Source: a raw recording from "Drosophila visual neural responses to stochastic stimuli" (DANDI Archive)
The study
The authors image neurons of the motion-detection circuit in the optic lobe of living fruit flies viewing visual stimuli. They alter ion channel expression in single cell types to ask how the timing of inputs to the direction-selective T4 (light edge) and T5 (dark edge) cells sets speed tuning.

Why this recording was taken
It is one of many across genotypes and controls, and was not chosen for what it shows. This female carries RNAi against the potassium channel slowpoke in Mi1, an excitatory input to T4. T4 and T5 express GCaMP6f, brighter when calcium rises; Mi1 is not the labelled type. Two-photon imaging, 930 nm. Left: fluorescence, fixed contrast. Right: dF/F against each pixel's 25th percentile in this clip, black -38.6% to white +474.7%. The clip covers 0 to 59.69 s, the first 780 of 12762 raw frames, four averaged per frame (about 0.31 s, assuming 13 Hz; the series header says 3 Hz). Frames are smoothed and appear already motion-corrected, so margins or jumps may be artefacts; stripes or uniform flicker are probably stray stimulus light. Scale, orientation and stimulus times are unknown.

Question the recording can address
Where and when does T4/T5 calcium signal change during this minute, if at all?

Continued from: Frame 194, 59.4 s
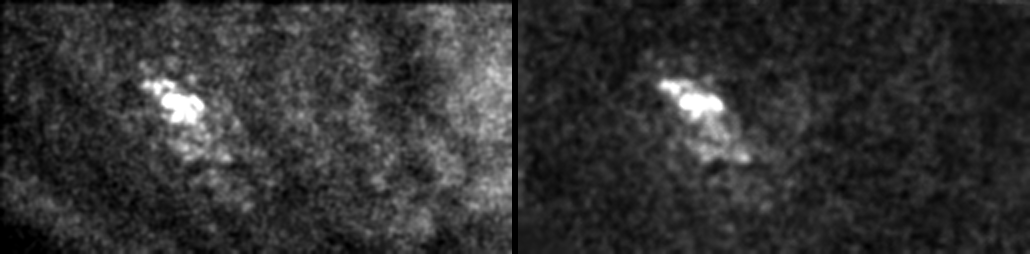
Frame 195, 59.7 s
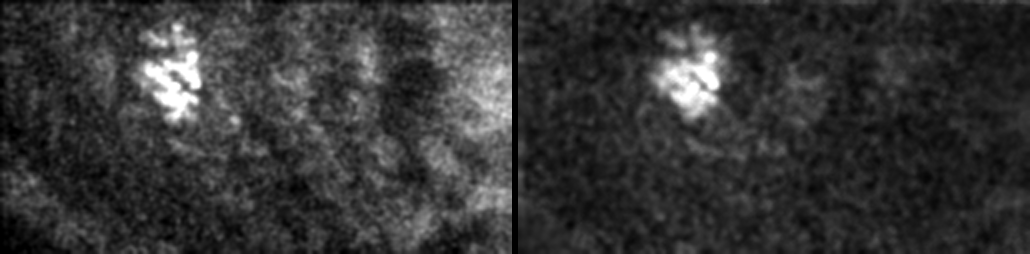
The fifth T4/T5 response is still moving across the field, and calcium now fills a broad, rounded cluster of discrete knobs, several at the dF/F ceiling. The cluster's nearer part overlaps the 59.4 s core, while newly active knobs extend further from the border where it entered. The trail behind drops to a faint remnant. This looks like recruitment of adjacent neurites, probably as a light edge enters their receptive fields, and the sequence closely matches 11.4 to 11.7 s.

Over this minute, localised T4/T5 calcium sweeps began near 10, 22.5, 33, 45.5 and 58 s, separated mostly by near-resting activity. The first, second and fifth ran one way, mainly in one band of processes. The third and fourth ran the opposite way, mainly in a neighbouring band. The background brightened with the first, third and fifth and darkened with the second and fourth. Light and dark edges moving in two opposite directions would explain all five, with T4 answering the light edges and T5 the dark ones in layers they share.

That assignment rests on stray light and known anatomy rather than a stimulus record. One fly cannot show what slowpoke loss in Mi1 changes. The last sweep is cut off before its decay.

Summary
T4 and T5 detect motion by comparing inputs from neighbouring points in visual space whose timing differs. Mi1 helps excite T4, so losing its slowpoke potassium channel could alter that timing. GCaMP6f here reports only T4/T5 calcium. These processes stayed near rest for much of the minute, interrupted by five local sweeps beginning near 10, 22.5, 33, 45.5 and 58 s. In each, groups of knobbed neurites lit in sequence along the field within a few seconds while earlier sites dimmed, as expected if an edge crosses mapped receptive fields. The first, second and fifth ran one way; the third and fourth ran the opposite way, mainly in a neighbouring parallel band. The background rose slowly with the first, third and fifth and fell with the second and fourth, by similar amounts in dark gaps and dense neuropil. That is probably stray light from light and dark edges crossing the screen, so T4 probably led the odd sweeps and T5 the even ones. The first four sweeps faded by about 12.9, 26.5, 35.7 and 50.5 s; the fifth is cut off. All timings assume 13 Hz acquisition.

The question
T4/T5 calcium clearly changes, in localised groups rather than across the tissue. It rises strongly in raw fluorescence as well as dF/F while the screen appears to brighten or darken, and is near rest both when it is steadily lit (19.4 s) and steadily dark (28.9 s). Dense neuropil stays in place and small jitters are far shorter than the sweeps, so bulk movement is an unlikely cause. Stray light lifts dF/F slightly everywhere during lit periods, so faint diffuse rises then deserve little weight. Clips from other flies in this dataset, one of the same genotype and a Mi4-driver genetic control, show similar background cycles and responses at similar times, with the third sweep reversed too, which supports a shared stimulus. Different imaging planes and single flies still prevent any conclusion about slowpoke loss. The split between T4 and T5 is inferred, since both carry the same label.

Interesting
1. One band fired for light and dark edges in one direction (sweeps 1, 2, 5), and its neighbour for both in the other (3, 4). Known anatomy puts T4 and T5 cells of the same preferred direction in one lobula plate layer, with opposite directions in adjacent layers (PMC5582866). These are therefore probably terminals in two such layers. Confidence is high for the reversal, moderate for the layers. Aligning the full recording to the stimulus file and adding a layer marker would test it.

2. A branched neurite brightens as each background rise begins, near 7.7 to 8.3, 31.7 to 32.3 and 55.7 to 57.2 s, whichever way the sweep then runs. It may be part of a light-driven cell reached early by the edge. Confidence is high that the site recurs, low for the cause. Mapping its receptive field with light and dark edges would test this.

3. The two darkening periods recruited extra groups, lit a pair of thin oblique strands 24 s apart, and left one border knob active well after its neighbours, to 24.9 and at least 49.2 s. Prolonged calcium entry in a T5 process is possible. Confidence is low for the cause. Imaging T4 and T5 separately, with matched control flies, would show whether this belongs to T5 and whether Mi1 slowpoke loss changes the T4 sweeps.

